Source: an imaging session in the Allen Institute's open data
# One picture splits the inhibitory cells of a mouse's visual cortex, and so does the end of the pictures

A mouse watched eight photographs flash on a screen for an hour. Under seven of them, the inhibitory neurons in a patch of its visual cortex behaved in the familiar way, responding strongly to a new picture and less to each repeat. Under the eighth, more than half of them grew more active for about eight seconds, while a small group fell almost to baseline. When the session ended and the pictures stopped altogether, largely the same cells rose and the same cells fell.

One reading is that ordinary pictures hold many inhibitory cells down even while exciting them flash by flash, and that the eighth picture fails to engage this restraint. If so, less vision can mean more activity among inhibitory cells. The evidence comes from one session in one mouse, and some of it resists the obvious wiring diagram.

## The circuit and the experiment

Cortical inhibitory neurons inhibit one another as well as their excitatory neighbours. Other work has shown that somatostatin cells in visual cortex prefer high contrast, that VIP cells prefer low contrast, and that the two oppose each other (Millman et al., 2020, eLife). In auditory cortex, somatostatin cells also strongly inhibit the NDNF cells of layer 1, the outermost layer (Abs et al., 2018, Neuron).

Here the calcium indicator jGCaMP8s was expressed in inhibitory neurons of all classes, so their interplay is visible but no cell's class is known. Two-photon imaging followed 510 cells in primary visual cortex, at eight depths from 40 to 292 µm under a square 400 µm wide. Activity is given as percentage fluorescence above baseline (ΔF/F), and differences as percentage points.

The mouse, an adult female, was learning to lick for water when the picture changed. Each picture flashed for a quarter of a second every three quarters of a second, in a series that typically lasted 13 flashes. She caught 30% of 269 changes and licked at 6% of comparable repeats. She walked for only 2% of the hour. Mostly she sat, giving the wheel a small twitch about every six seconds.

The standard responses were present. Flashes excited 86% of the cells, and a changed picture evoked about three times the response of a repeat. The population identified the new picture on 93% of held-out changes.

## One picture splits the population

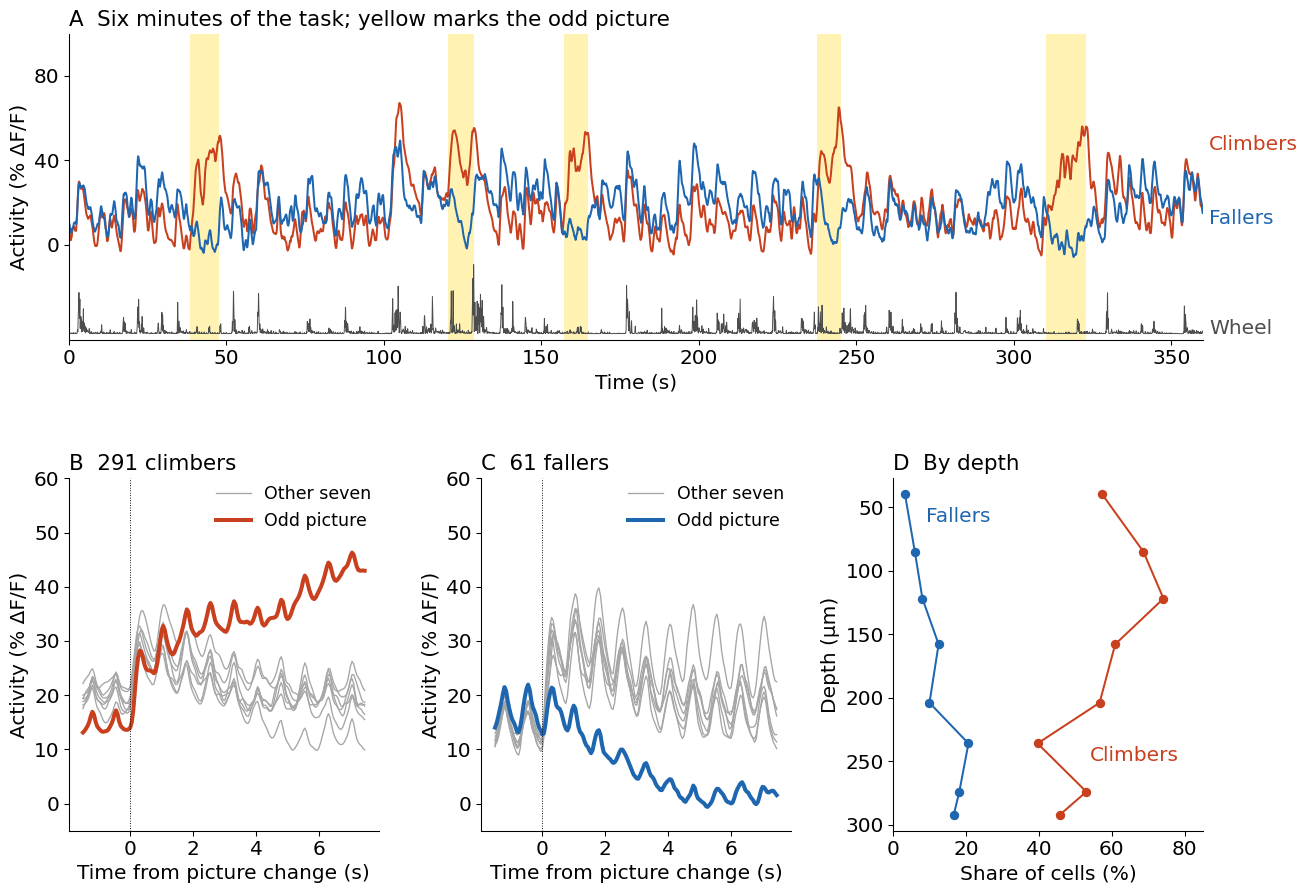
From the fifth flash of a series onward, 291 cells (57%) were reliably more active under one picture than under the rest. These "climbers" averaged 40% under this odd picture and 19% otherwise. Another 61 cells (12%), the "fallers", dropped from 19% to 2%. No other picture raised more than 96 cells. The population as a whole averaged 29% under the odd picture and 15 to 21% under the other seven. For most of the time the two groups rose and fell together, and they parted when the odd picture came on (panel A).

The climbers were not simply responding more to each flash. Their brief rise after a flash of the odd picture was 3.2 points, within the range of 1.5 to 4.4 for the others. What grew was the level on which those responses rode, which persisted through the gaps between flashes.

Nor was the odd picture uniquely weak. Its first flash raised the population by 10.5 points, against 11.7 for the others. Its repeats evoked a small response, about 3%, in the neuropil, the mesh of inhibitory axons and dendrites between the cell bodies. But two other pictures were just as weak there, and weaker in the cell bodies, and neither produced a climb.

The split was repeatable. Cells chosen from half of the picture series all shifted in the same direction in the other half, and shuffled picture labels never produced more than one climber. Movement did not cause it. When the mouse had been still and had not licked for three seconds, the odd picture still raised climbers by 28 points and lowered fallers by 14. The neuropil brightened by about 4% around both groups. Subtracting its stray light enlarges the fallers' drop, but 79% of them dimmed even without that correction.

The balance changed with depth (panel D). In the upper four planes, 65% of cells were climbers and 7% were fallers. In the lower four, the shares were 49% and 16%. Responses to individual flashes ran the opposite way to the climb, growing from a median of 1.6 points at 40 µm to 5.4 at 292 µm. Deeper cells thus followed each flash more strongly, while upper cells more often carried the slow signal. This probably reflects a changing mixture of cell classes, with NDNF and VIP cells common near the surface.

## The fallers miss their response before the climbers pull ahead

The fallers were strongly visual cells. Under the other pictures, their flash responses were about twice those of the climbers. They registered the odd picture at once, by responding weakly to it (panel C). Their shortfall relative to other pictures was 9 points on the first flash and had nearly reached its final 18 points by the third, although their own level took about five seconds to sink to baseline.

On that first flash the climbers responded as they did to any new picture (panel B, where the grey curves start higher because some follow the odd picture). They were 14 points ahead after three seconds and about 28 ahead after seven or eight. When another picture took over, half of the excess vanished in roughly two seconds.

This order would fit release from inhibition. Most pictures would drive the fallers, perhaps somatostatin cells, which would restrain the climbers. The odd picture would fail to drive them, and the restraint would lift. Some of the slowness is probably calcium accumulating, since estimated firing reached about two thirds of its final excess by the third flash. Some could be intrinsic: neurogliaform cells in layer 1 start firing late and accelerate under steady input (Meng et al., 2023, Journal of Neuroscience).

Two observations count against a simple seesaw. Across showings of the odd picture, climbers were if anything higher when fallers were higher (correlation about 0.3, allowing for movement and time), though shared arousal could hide an opposition. Also, a second picture lowered 209 cells and pushed the climbers down to 13% without raising the fallers. The fallers therefore cannot alone set the climbers' level. The restraint may come from cells outside the imaged volume, or the odd picture may also supply a slow excitation of its own.

## The same cells rise when the pictures stop

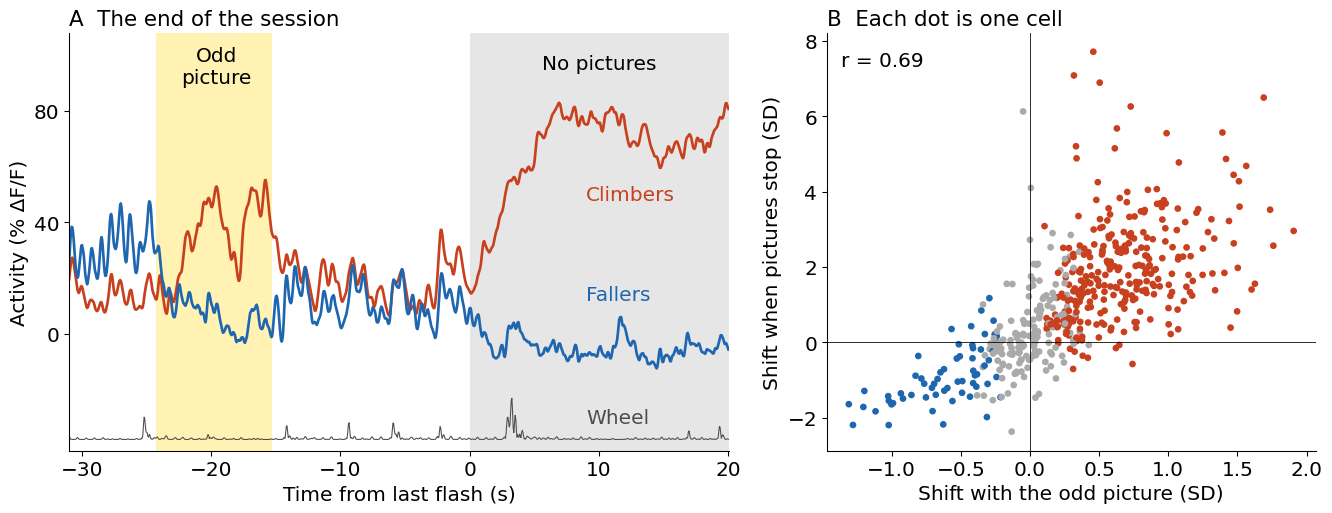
The recording ran for 20 seconds after the last flash, with the screen presumably grey. Over about seven seconds the climbers rose, and they held an average of 72%, against 14% under ordinary pictures late in the session. That matched their level during walking, although the mouse made only one notable twitch and did not lick. The fallers sank from 18% to just below their estimated baseline. In all, 97% of climbers went up and 85% of fallers went down.

Cell by cell, the shift at the end resembled the shift under the odd picture, with a correlation of 0.69 (panel B, where each cell is scaled by its own standard deviation). The other seven pictures gave values from −0.32 to 0.07. None of 172 equally long stretches without the odd picture exceeded 0.47. Allowing for each cell's sensitivity to movement left the match intact.

This is the main reason to think that the odd picture lacks something the others supply. Perhaps it has little of the contrast or texture that drives the fallers, in the part of the visual field that this patch of cortex sees. That is a guess, because the pictures were not available to inspect. It predicts that another patch would have a different odd picture, or none.

There is a precedent in this task: familiar pictures suppress VIP cells, which ramp up when an expected flash is omitted (Garrett et al., 2020, eLife). The present session suggests that a related rise can last for many seconds and can occur while pictures are still arriving on schedule. It also involves such a large share of cells that VIP cells alone are unlikely to account for it. The ending happened only once, however, and surprise at the missing flashes may have contributed.

## The climb strengthens within the hour

With the mouse still, the odd picture raised the climbers by 16 points in the first 20 minutes, then by 32 and 31 points in the next two thirds of the session. Their level under the odd picture correlated with elapsed time (0.53 across 27 series), while their level under other pictures did not (0.03). The fallers' drop hardly changed, at 14, 13 and 16 points. The climbers' responses to twitches and picture changes did not grow, which argues against a drifting focus as the cause.

The only other long blank, the 20 seconds before the first flash, produced little climb. There the fallers already sat 16 points below their level under pictures, but the climbers were only 8 points above theirs, even though the mouse was restless. The match to the odd picture was correspondingly weak, at 0.29. So an empty screen does not automatically produce the full climb, and a similar loss of faller activity can accompany very different rises.

One possibility is that prolonged stimulation builds up an excitability in the climbers which shows only when their restraint is withdrawn. A gradual change in alertness could do the same. One hour cannot establish that this is learning.

## Nearly every cell rises before a lick, but the signal belongs to movement

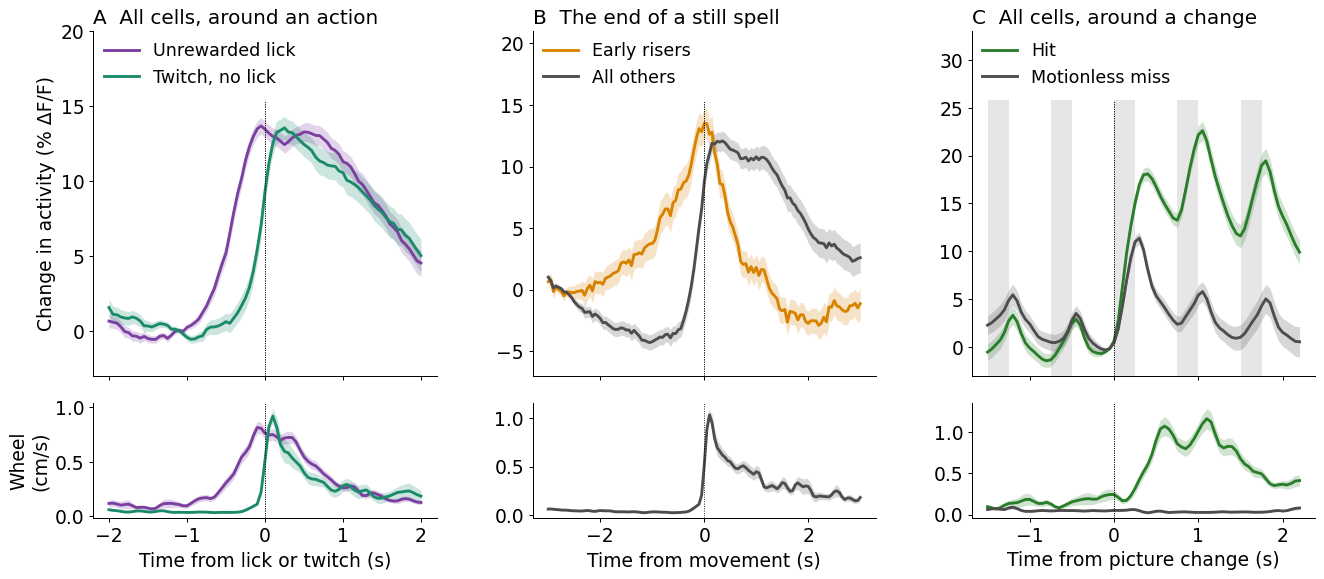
Before 181 unrewarded bouts of licking that were well separated from any picture change, 91% of the cells were already elevated in the last 0.1 to 0.3 seconds. The population reached half of its 14-point rise 0.4 seconds before the tongue touched the spout (panel A).

This looks like preparation to lick, but the wheel gave it away. The body typically began moving 0.3 to 0.4 seconds before the lick. Moreover, 111 twitches with no lick produced the same 14-point rise, distributed across cells in almost the same way (correlation 0.94). The rise began about 0.3 seconds before a twitch became clear on the wheel, although smaller movements could have gone undetected.

Small movements therefore mattered a great deal in this nearly stationary animal. Recent wheel movement accounted for about half the variance of the population's mean activity. Real walking raised the mean from 13% to 64%. A broad arousal or motor-related input is the probable source. No pupil or eye record was available to separate the two.

Climbers and fallers each gained 12 points after a twitch, and a cell's coupling to movement said almost nothing about its response to the odd picture (correlation 0.06). The circuit thus has two largely independent slow influences. Movement pushes nearly all its cells the same way, while the picture can push them apart.

A minority ran against the crowd during still spells (panel B). Between three seconds and half a second before a movement, 270 cells were still fading from the previous one, but 48 were rising, by about 6 points. These early risers peaked as the movement began and then dropped quickly. Of the 48, 39 lay in the upper four planes. The pattern held in uncorrected fluorescence and in movements not used to choose the cells, which are the ones plotted.

They are unlikely to be issuing a command. Recent behaviour and the picture on screen predicted an imminent movement modestly, scoring 0.66 where 0.5 is chance, and adding all 510 cells barely changed that score. About a third of their rise also occurred when the mouse went on sitting still, as they recovered from a dip after the last movement. Nor do they prefer rest: nearly nine in ten were more active during walking, when the group averaged 42% against 19% at rest. They may follow a build-up of arousal that tends to end in a twitch.

## The circuit registers changes that the mouse misses

On 60 missed changes the mouse neither licked nor moved the wheel appreciably. The population still responded by 9.8 points, four times its response to repeats of the same pictures, and 330 cells showed the increase individually (panel C, where grey bars mark flashes). A readout of the first 0.3 seconds recognised 86% of all missed changes, while mistaking about 9% of repeats for changes. Fresh, unadapted visual input is the likely cause.

Hits did evoke more. Between 0.1 and 0.2 seconds after the change, the response was 9.7 points on hits and 6.8 on misses, among trials where the mouse had licked recently and was sitting still. Excluding trials with early movement narrowed this to 7.9 against 6.6, a small difference. During periods of licking, activity before the change did not distinguish hits from misses.

Even the climb had no detectable cost. The mouse caught 12 of 35 changes that ended a series of the odd picture (34%), against 29% of the rest. She caught 6 of 34 changes into it, not reliably fewer than for other pictures. A third of all her misses came when she had not licked for at least half a minute. At this stage of training, her failures seem to lie mainly in staying engaged and in using a signal that visual cortex already carries.

## Two layer 1 cells that tell a twitch from a walk

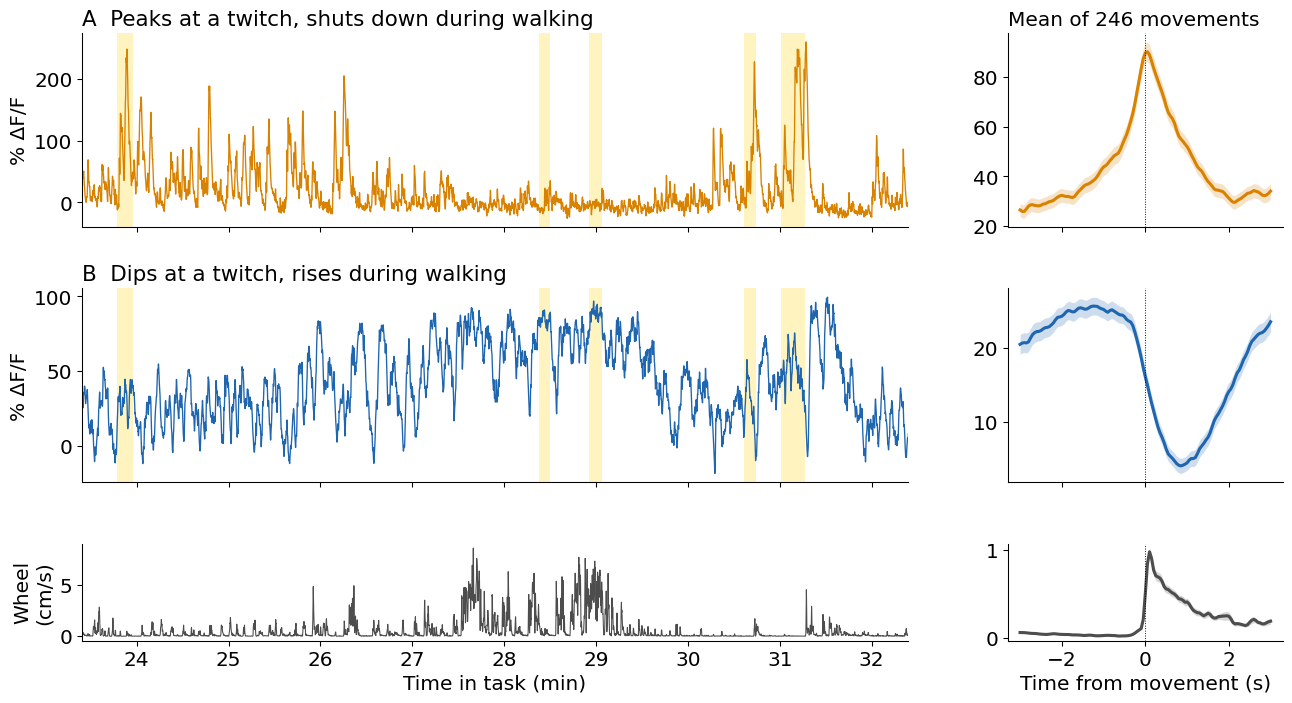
Two cells at 40 µm depth, about 250 µm apart, showed that brief and sustained movement can go with opposite changes in one neuron.

The first was a strong climber and an early riser. It averaged 105% under the odd picture and 25% otherwise, and it rose from 28% to 90% over the three seconds leading into a movement. Yet it shut down for nearly three minutes around the session's one long spell of walking. The odd picture appeared twice in that spell (yellow bands) and evoked nothing, as happened on only three of its other 35 showings. The cell recovered about a minute after the walking ended, and the next two showings drove it to 100% and 119%. Behavioural state seemed to veto its largest visual effect, and for longer than the movement itself lasted, as a slow neuromodulator might. Other work has found a neurogliaform subtype that is most active at rest (Bugeon et al., 2022, Nature).

The second cell did the reverse. It dipped after 97% of 246 movement onsets, by 19 points on average, while its four nearest neighbours brightened. During walking it rose to 65%, from 23% at rest. Fast inhibition from those neighbours, combined with slower excitation from arousal, could produce this pattern. A shift in focus cannot be wholly excluded for a single cell. These two were picked as extremes: only about 3% of all cells dipped after a twitch, and a similar share were less active during walking.

## What remains open

This session suggests that the average activity of inhibitory cells is a poor guide to how strongly a patch of cortex is being stimulated. A picture with modest flash responses produced the highest sustained activity of the eight, and the end of the pictures produced more still. Whether excitatory neurons then receive more inhibition depends on who the climbers are. VIP cells would tend to free them, whereas neurogliaform cells would damp their dendrites. Identifying these same cells by their genes, and silencing the fallers during an ordinary picture, would test whether the climb is truly a release.

